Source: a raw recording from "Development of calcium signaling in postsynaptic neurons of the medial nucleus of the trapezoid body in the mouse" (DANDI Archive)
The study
The medial nucleus of the trapezoid body (MNTB) is a relay of glycinergic neurons in the auditory brainstem, each driven by a giant glutamatergic synapse, the calyx of Held. The authors imaged calcium in brainstem slices from mice aged one day to three weeks, spanning hearing onset (about day 12), while giving transmitter receptor agonists or trains of electrical stimuli.

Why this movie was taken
It is one recording of many, collected to compare calcium signalling through different receptors across ages. Here DHPG, an agonist of group I metabotropic glutamate receptors, was applied to a slice from a male mouse at postnatal day 7. Dose and application time are not stored. Widefield fluorescence of GCaMP (brighter when calcium rises); the GCaMP variant and expressing cell types are not given. Left: raw fluorescence. Right: change from each pixel's level in the first 40 s, roughly corrected for bleaching (dark grey none, black -6.1%, white +18.4%). 199 frames, about 3 s apart, 0 to 595 s; pixels binned 3x3; scale not recorded. Motion is not corrected: paired light and dark edges on the right suggest tissue movement, and uniform shifts or bands may be optical. Out-of-focus light is included.

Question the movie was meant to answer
Does calcium in MNTB neurons of this age change when DHPG is applied, and if so when, in which cells and for how long?

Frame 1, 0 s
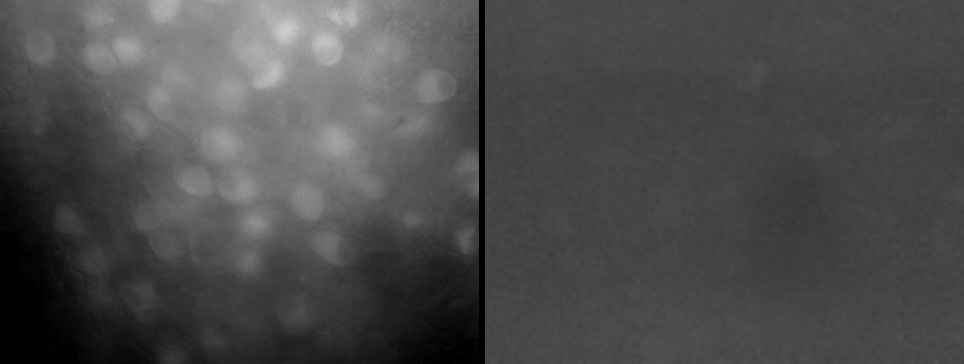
The MNTB's principal neurons are at rest here, before any visible response to DHPG. The rounded, scattered somata that glow with GCaMP have the shape and packing expected of these glycinergic cells, though the marker alone does not prove their identity, and the haze between them mixes neuropil with out-of-focus cells. In the mature circuit, each neuron is driven by one calyx of Held, whose glutamate opens AMPA and NMDA receptors, and it relays precisely timed inhibition to other auditory nuclei. At postnatal day 7, before hearing onset, the calyx is still maturing, and in other work its activity comes from spontaneous bursts originating in the cochlea.

DHPG bypasses the synapse's ionotropic receptors and activates mGluR1 and mGluR5. These typically couple through Gq and phospholipase C to IP3, which releases calcium from the endoplasmic reticulum; store-operated entry or depolarization may add more.

Brightness differences among somata probably reflect indicator expression and depth as much as resting calcium. The change map is nearly flat, as expected for a frame within its own baseline. One bright soma in the upper field sits marginally above its baseline average, too weakly to call a transient, and the broad dim patch ignores cell boundaries, so it is probably optical.

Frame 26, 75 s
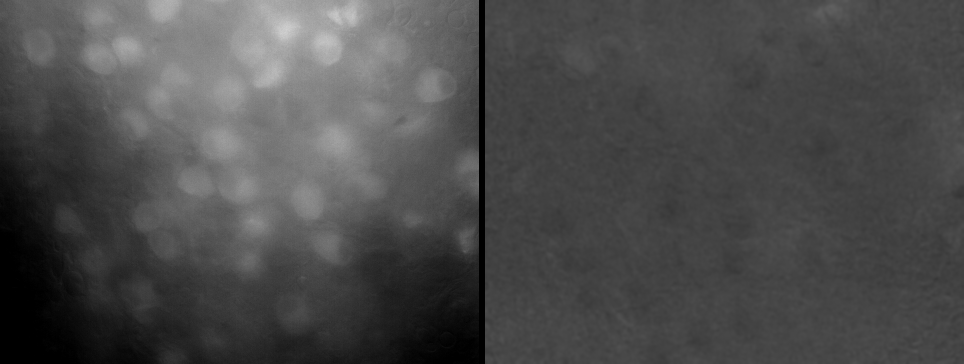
The neurons have not shown a convincing calcium response by 75 s: no soma brightens as a whole and separates from its neighbours, as Gq-driven store release would be expected to make it do. Either DHPG has not yet reached effective levels in the tissue, or the response is too small to detect; with the application time unknown, this interval cannot distinguish them.

From about 51 s, a faint mottling builds gradually in the change map. Several somata sit slightly below baseline, while a soma near the upper left and the bright cluster at the top edge sit slightly above it. A real fall in resting calcium is possible, but slow drift in focus or position, with uneven bleaching, is more likely: the changes are only a few percent, and the cell at the right edge shows adjoining light and dark borders. The broad dim patch seen at the start was gone by 12 s, which supports its optical origin.

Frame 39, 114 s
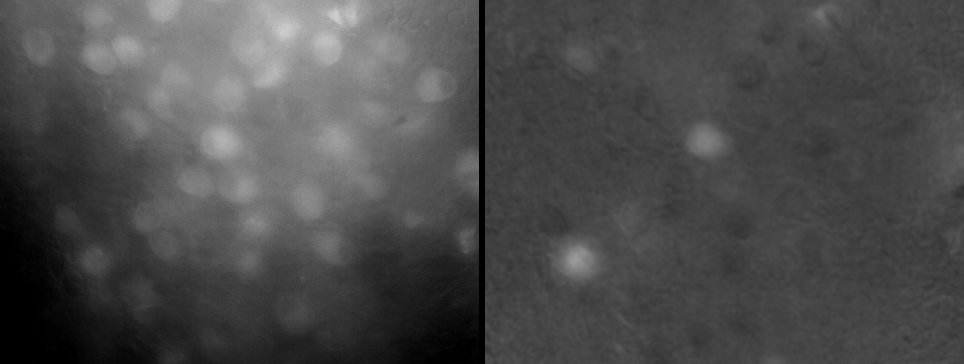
Two cells have now raised their somatic calcium, the first convincing responses here. A soma at the dim lower-left edge, barely visible before, lights up between 96 and 102 s and keeps brightening to nearly 8% above baseline; its blurred outline suggests that it lies below the focal plane. A central soma is only faintly raised at 102 s, climbs steeply by 108 s, and holds near 6% at 114 s. Both brighten as whole cells without paired dark edges, so this is not tissue movement.

A rise over several seconds that is then held fits DHPG reaching the cells and driving Gq-IP3 store release, probably with some calcium entry. Spontaneous activity remains possible, since the application time is unknown. The staggered onsets suggest that each cell crosses its own threshold, set perhaps by drug access, receptor density or store filling. Most neighbours remain silent, and the slight brightening between the two responders is too weak to call. Young astrocytes can also express mGluR5, so the lower-left cell's identity is uncertain.

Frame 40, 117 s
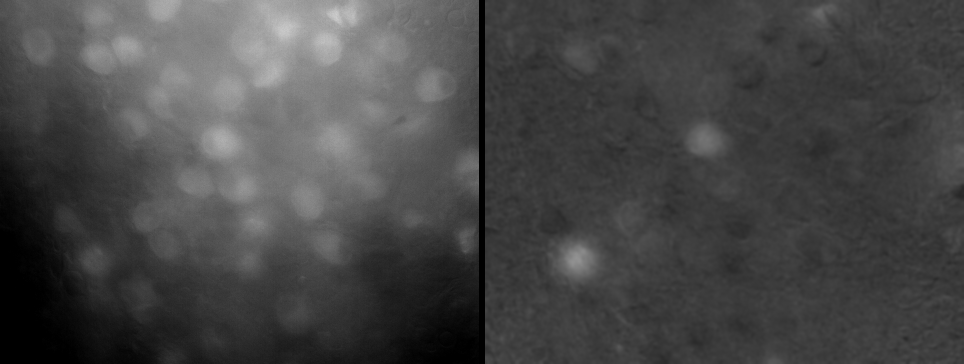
The two responding cells keep their calcium raised, and no further neuron has clearly joined them. The lower-left cell stays close to its 114 s level. The central soma looks slightly dimmer, but the whole field darkens with it, so most of that drop is probably optical and does not establish that its calcium is being cleared.

The central cell has now been elevated for about 9 s and the lower-left cell for about 15 s. GCaMP variants generally decay within a few seconds or less, so calcium is probably still being supplied, by continuing IP3-driven release, entry across the membrane or repeated firing. This makes one brief spontaneous burst less likely, though not prolonged spontaneous activity.

The soma just below the central responder remains only faintly raised, too little to count as recruited. Dark crescents along some upper somata suggest slight tissue or focus shift, not falling calcium.

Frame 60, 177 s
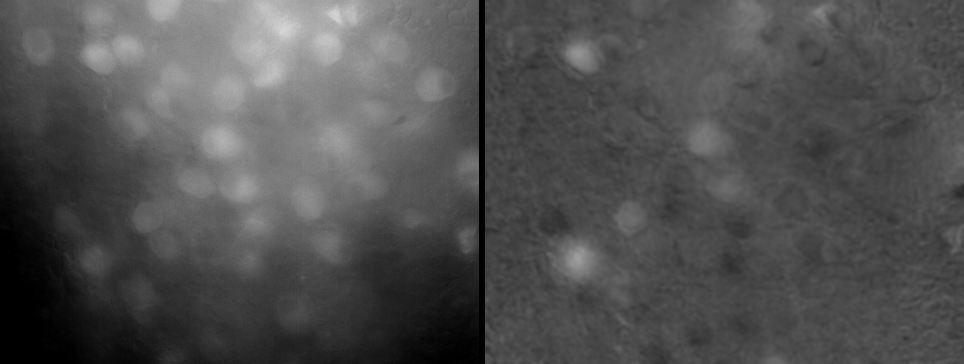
More cells are joining the response, but slowly, while the first two stay elevated. The upper-left soma climbs gradually from 117 s and most clearly after about 156 s, reaching about 7% and passing the central responder. The soma just below the central cell and another between the two first responders also rise by smaller, graded steps, to about 4%, now enough to count as weak recruitment. A group of overlapping somata at the top centre, the upper cluster, lifts only by 177 s and is still uncertain; it is separate from the edge-shadowed group at the top margin that was faintly raised at 75 s.

The lower-left and central cells have now held raised calcium for over a minute, with little or no decline. IP3-driven release alone would tend to deplete stores, so entry through store-operated or TRPC-type channels, or depolarization, probably sustains it; in cultured cortical neurons, store-operated entry maintains the DHPG signal after its first peak (PMC5735122). The slow ramps may reflect gradual drug entry or weaker receptor coupling.

The upper-left cell's small elevation at 75 s, which I attributed mainly to drift, may have been the start of this rise. Many neighbours remain flat; the darker somata more likely reflect focus or position drift than bleaching, because the field as a whole has not faded.

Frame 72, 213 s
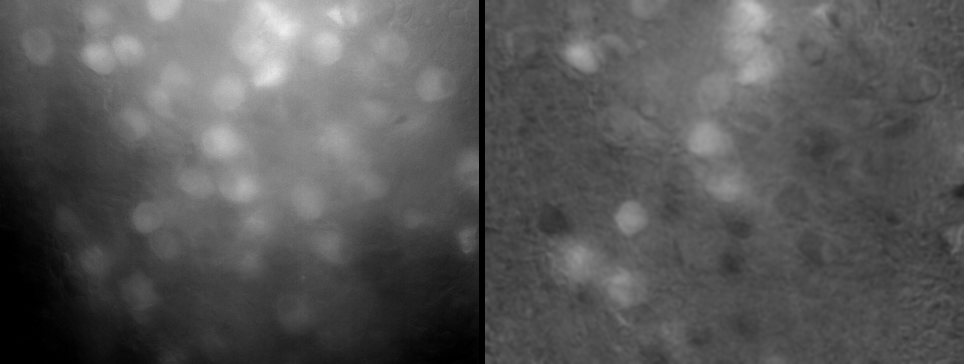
The response is still recruiting cells, and its earliest responder has begun to slip back. The upper cluster, uncertain at 177 s, is now clearly responding: its upper part rises by about 189 s, and its lower lobe follows by 201 s and brightens to 213 s, both reaching about 10%. These overlapping cells may each be crossing threshold separately; the sequence alone does not show calcium spreading between them. A soma beside the lower-left responder also ramps up, and the small soma between the first two responders strengthens. The soma just above the central cell is only faintly raised, perhaps partly from scattered light, because the haze around it has begun to lift too.

The lower-left cell has dimmed slightly since about 183 s, from roughly 8% to 7%, while its neighbour brightens, so a field-wide optical change cannot explain it. Receptor desensitization, store depletion or stronger calcium extrusion could each be trimming its supply, though a local focus shift remains possible. The central and upper-left cells are still climbing, the central one from about 5% to nearly 9% since 177 s, so decline is not general. Many somata still show no rise, consistent with uneven mGluR coupling or drug access.

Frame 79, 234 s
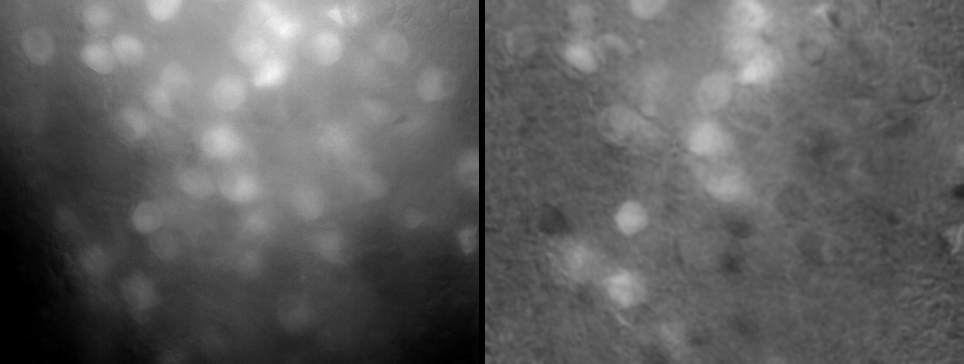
The response is still building across the upper and central MNTB, and each cell follows its own course. The soma just above the central cell climbs steadily and stands out as a whole, rounded cell by 228 to 234 s, so scattered light no longer explains its rise and I count it as recruited. The lower lobe of the upper cluster strengthens to about 13%, the top-edge soma to its left to about 9%, and somata left of centre lift above the brightening haze. The central cell and the small soma between the first responders also keep rising, both past 10%.

The earliest, lower-left responder stays near 7 to 8% above its starting level while its neighbour overtakes it. It merely stands out less, because the surrounding glow has climbed. Part of its light now comes from that glow, so its own calcium is probably slipping, through desensitization or store depletion, although its total signal does not show a fall. The upper-left cell likewise still creeps upward.

The central cell has stayed elevated for over two minutes, which continues to favour sustained entry or repeated firing over a single emptying of stores. Many somata, especially toward the right, still show little or no rise.

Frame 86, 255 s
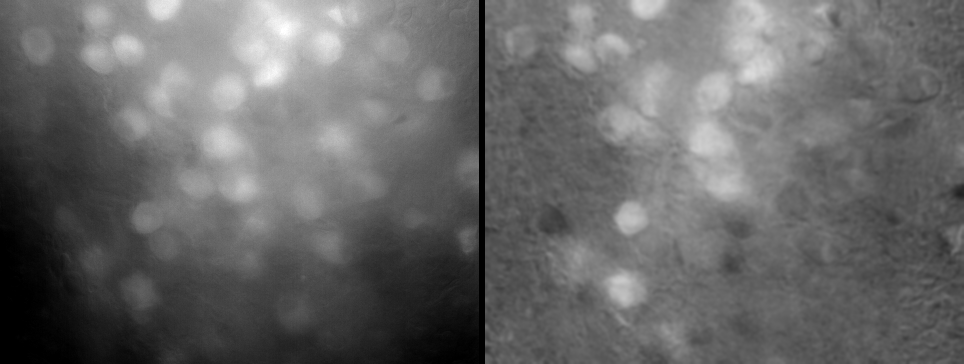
The response is still widening through the upper and central MNTB, and no member has clearly fallen back. The soma just above the central cell climbs steadily until it nearly matches it, and the somata left of centre strengthen over several frames to about 10 to 11%. The neighbour of the upper-left responder changes from a bright rim to a mostly filled soma by 255 s, so its calcium is probably rising, although tissue shift may still exaggerate its edge.

The earliest, lower-left responder looks faint only because its surroundings have brightened: its own signal is still 7 to 8% above its start, as it was at 114 s. Its excess over the local glow has roughly halved since 177 s, which suggests that calcium in this cell is waning beneath a rising background. The upper-left responder is still level or rising.

To the right of centre, a previously dark patch becomes raised around a soma, possibly late recruitment. The haze lifts across the cell-rich tissue, most around the central and upper groups, from neuropil or out-of-focus cells that are also responding and from light scattered by bright somata. Late, graded onsets fit slow drug entry or weaker mGluR coupling; calcium passing between cells is not shown.

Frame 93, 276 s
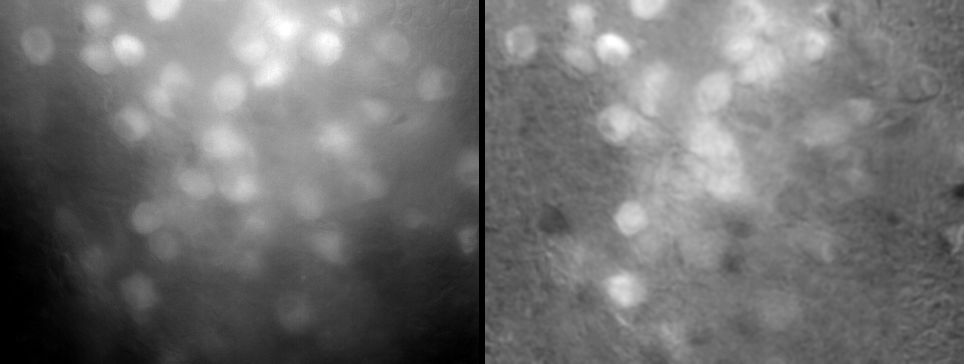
Calcium responses are spreading to new cells across the MNTB while the first groups level off near their peak. The neighbour of the upper-left responder climbs steeply from about 250 s to become the strongest signal, near 17%, and its soma also brightens in the raw fluorescence. This confirms a real rise, although its dark lower edge shows that tissue shift still contributes. The soma right of the upper cluster rises almost as much, to about 13%. The far upper-left soma brightens mainly at its rim, and two somata right of centre rise more gradually, so the late recruitment suspected there is now convincing. A faint, rounded soma low in the field may be starting too.

The central cell, the upper cluster's lower lobe and the soma just above the centre reach plateaus near 14%, and none has clearly begun to fall. The upper-left responder is still level, and the earliest responder keeps its 8% or so, though both are increasingly lost in the brightening haze. Probably each cell balances mGluR-driven release and entry against desensitization, store depletion and extrusion on its own schedule. The steep late rise suggests that a cell can cross a release threshold well after its neighbours, though spontaneous firing could also trigger it.

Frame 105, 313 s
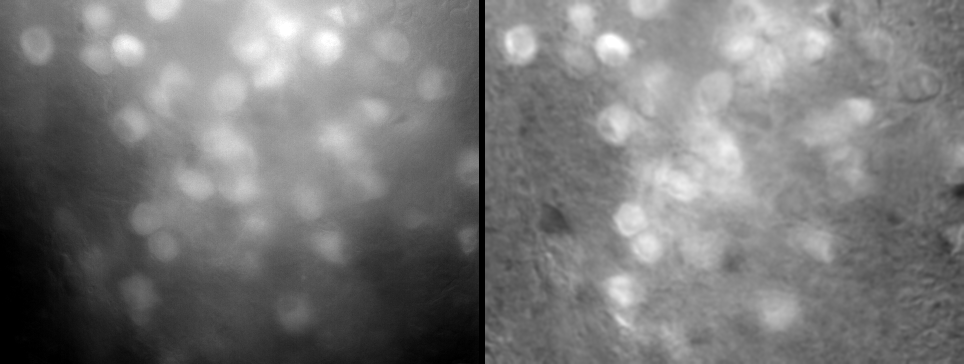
The response is still recruiting neurons, now at the lower, right and far-left margins, while parts of the centre and top begin to decline. The far upper-left soma steps up between about 282 and 288 s, and its fuller ring is consistent with cytosolic GCaMP around a dimmer nucleus. The low soma suspected at 276 s is now confirmed as it climbs steadily. The cell just below the small lower-left-of-centre responder, which barely stood out from its surroundings at 276 s, climbs to match it at about 15%. A soma left of the central group follows from about 294 s, and those at right and lower right brighten more gradually.

The upper cluster's lower lobe, the soma just above the central cell and the earliest responder are now falling from their plateaus, by one to two percentage points or less, so a uniform optical change cannot explain the pattern. Probably cells late to reach Gq-driven release are ramping up as earlier ones desensitize or clear calcium. New responders appear in separate places with no travelling front, which favours individual thresholds or drug access over a wave. Some somata remain unresponsive; one just above the first responder has stayed dark within rising haze throughout.

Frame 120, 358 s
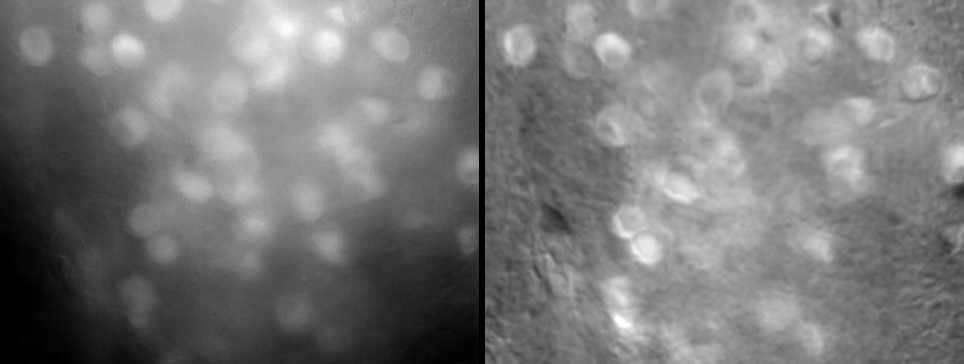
The calcium response is shifting toward the right side of the MNTB while the central group declines. The upper-right soma, barely above its surroundings at 313 s, stands out from about 328 s and most strongly by 358 s, near 12%. Its outer neighbour and a right-of-centre soma climb over the same half minute; the first two also brighten in the raw fluorescence, so edge effects from tissue shift cannot explain these rises. The right-edge cell brightens most of all, from about 5% to 14%, though its dark border shows that movement contributes. A small cell beside the low soma emerges by 340 to 349 s and equals it by 358 s.

The central and upper groups and the neighbour of the upper-left responder fade, while the low soma holds its level. The small lower-left-of-centre responder also dims as the cell below it overtakes it, so desensitization or calcium clearance probably proceeds on each cell's own schedule.

The rightward bias in late recruitment is new: it could reflect slower drug access or regional differences in mGluR coupling, but onsets remain too scattered to call a wave.

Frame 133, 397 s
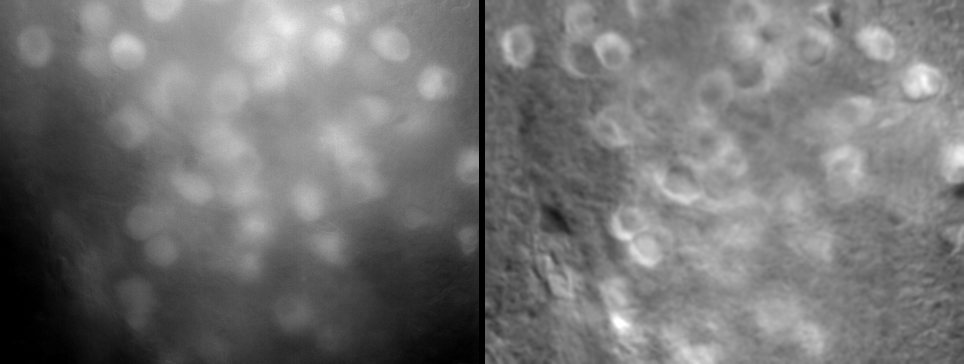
Calcium is now falling in most of the responding MNTB cells, with the strongest continuing rise at the right margin. The outer neighbour of the upper-right soma keeps climbing, from about 12% to nearly 16%, and becomes one of the strongest responders, brightening in the raw fluorescence too. The upper-right soma itself and the right-edge cell stay raised, and a soma at the lower edge strengthens more gradually. A rounded soma right of centre, which had lain below its surroundings while its neighbours responded, now reaches about 10% and stands out from the haze in the raw fluorescence as well, so I count it as a late, weak responder.

The soma left of the central group dims progressively from a filled profile to a lower crescent. The lower-left-of-centre pair, the right-of-centre soma recruited earlier and the neighbour of the upper-left responder also fade over tens of seconds. Receptor desensitization or store depletion is probably letting pumps and exchangers outpace calcium supply, though drug washout cannot be excluded.

Several fading cells keep bright rims around dark centres, so focus drift or swelling may contribute; the tissue itself is spreading outward, by almost 2% since the start. This weakens my 313 s reading of the far upper-left ring as cytosolic calcium around a nucleus.

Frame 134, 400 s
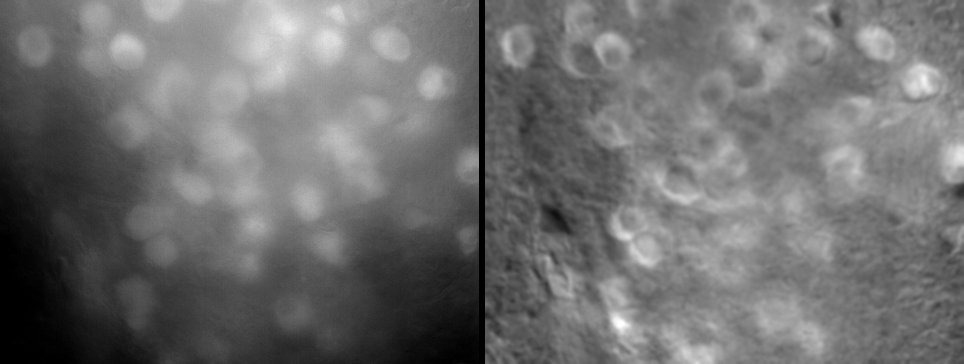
The MNTB cells hold the pattern they had 3 s earlier: no new cell is recruited, and no responder clearly gains or loses calcium. The upper-right soma and its outer neighbour stay raised, while the central and upper groups remain as weak rims. The slight darkening across the central tissue is shared by cells and the haze between them, so it is probably optical rather than a step in calcium clearance.

This stability over one frame fits the slow kinetics so far, in which supply and removal drift apart over tens of seconds rather than in fast, spike-like transients. Repeated firing could still be hidden, because a 3 s frame interval would miss or blur single events.

The soma left of the central group still pairs a bright lower crescent with a dark upper interior, so tissue shift or a shape change probably contributes to the fading I described at 397 s, and its calcium level cannot be read from that crescent alone.

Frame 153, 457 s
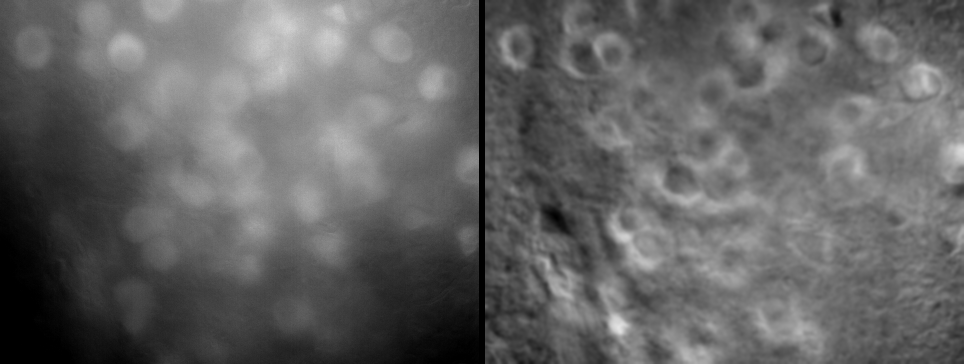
Calcium is now falling in the late responders too, and no new cell is clearly recruited. The upper-right soma fades steadily from a filled profile at 400 s to a rim by about 439 to 457 s, losing nearly half of its signal. Its outer neighbour declines later, mostly after 427 s, but keeps some signal inside. Both also dim in the raw fluorescence, as does the soma left of the central group. The lower cell of the lower-left-of-centre pair and the late-responding soma right of centre also fade, and the right-edge cell and the small bright cell near the lower margin decline more slowly.

This gradual decline fits pumps and exchangers overtaking a waning supply as receptors desensitize, stores run down or DHPG washes out. The 457 s frame itself is about 1% darker across the whole field than the frames on either side, so it exaggerates the fall.

Many former responders now have nearly complete rims around dimmer interiors. The tissue has spread outward by about 2.5% since the start, but the rims remain when that displacement is allowed for. Swelling of the somata or axial focus drift is therefore more likely than sideways movement, and the rims do not show sustained calcium.

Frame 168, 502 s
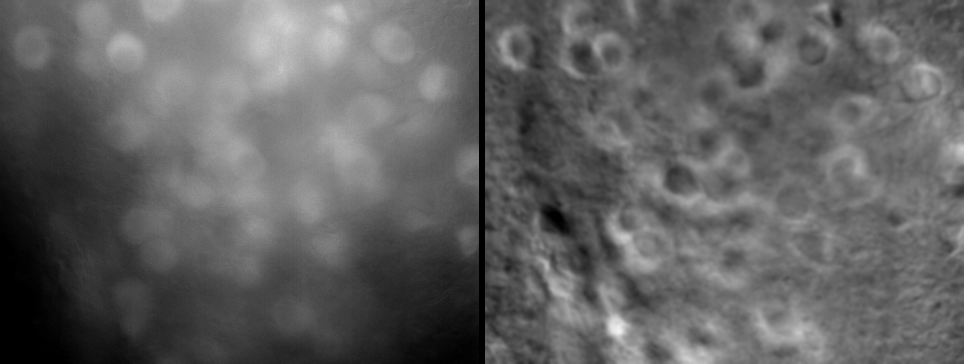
Most MNTB cells continue to drift back toward resting calcium, slowly and with no new recruitment. The outer neighbour of the upper-right soma falls to about half of its peak by 502 s and dims in the raw fluorescence, leaving little inside that exceeds the surrounding glow. The right-edge cell also weakens. Removal by pumps and exchangers therefore probably now exceeds supply even in the last strong responders, though receptor desensitization, store depletion and DHPG washout remain indistinguishable.

The late-responding soma right of centre emerges gradually from about 472 s as a disc slightly darker than its surroundings, and the interiors of the soma left of the central group and of a low central cell darken too. These three cells are still about 1 to 4% above their own starting levels, so they have not fallen below resting calcium; they look dark because the tissue around them remains brighter. Loss of focus, which spreads light from somata into the gaps between them, would add to that contrast.

The small bright cell near the lower margin stays raised, but strong edge contrast nearby makes sustained calcium there uncertain.

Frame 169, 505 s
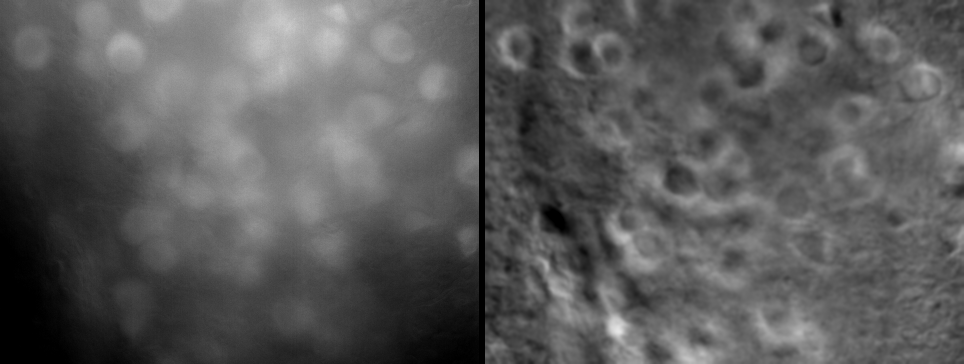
The MNTB cells show no resolvable change in calcium over these 3 s: no soma is newly recruited, and no former responder clearly gains or loses signal. The central tissue darkens slightly, but somata, their rims and the haze between them dim together, so this is probably an optical fluctuation rather than a synchronized step in calcium removal.

The soma left of the central group keeps its dark interior and bright lower rim, and the disc right of centre keeps its faint contrast with its surroundings. These differences therefore outlast the shared flicker. They show somata dimmer than the glow around them, as a lasting focus shift or earlier clearance in those cells could produce, not calcium below its starting level.

The stillness fits the slow return seen since about 400 s, in which pumps and exchangers probably outpace a dwindling mGluR-driven supply over tens of seconds. No fast, resurgent transient appears, although brief firing could be missed at this frame interval.

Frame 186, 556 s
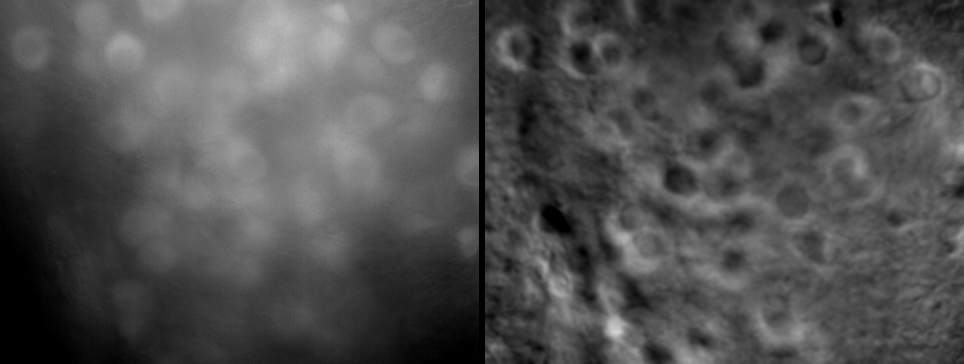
The MNTB cells continue their slow return to rest, with no new recruitment and no second wave of calcium release. The fall is shared by somata and the haze between them: the upper-right soma and its outer neighbour both lose further signal, and the upper cell of the lower-left-of-centre pair loses more of its ring. Central and upper former responders now sit at or slightly below their starting level, while cells at the right margin and a few low ones remain a few percent above theirs. The 556 s frame is about 1% darker than those on either side, so its deepest shadows are partly optical.

The soma right of centre becomes a clearer, evenly dark disc, yet it is only back near its own starting level and looks dark against brighter surroundings. The low central soma behaves similarly. Extrusion lowering calcium below rest is possible only in the cells that have really dropped, chiefly the first lower-left and the upper-left responders, and there the continuing loss of focus and outward spread of the tissue could explain it as well.

The small bright cell near the lower margin persists but weakens slightly; movement nearby still obscures its calcium.

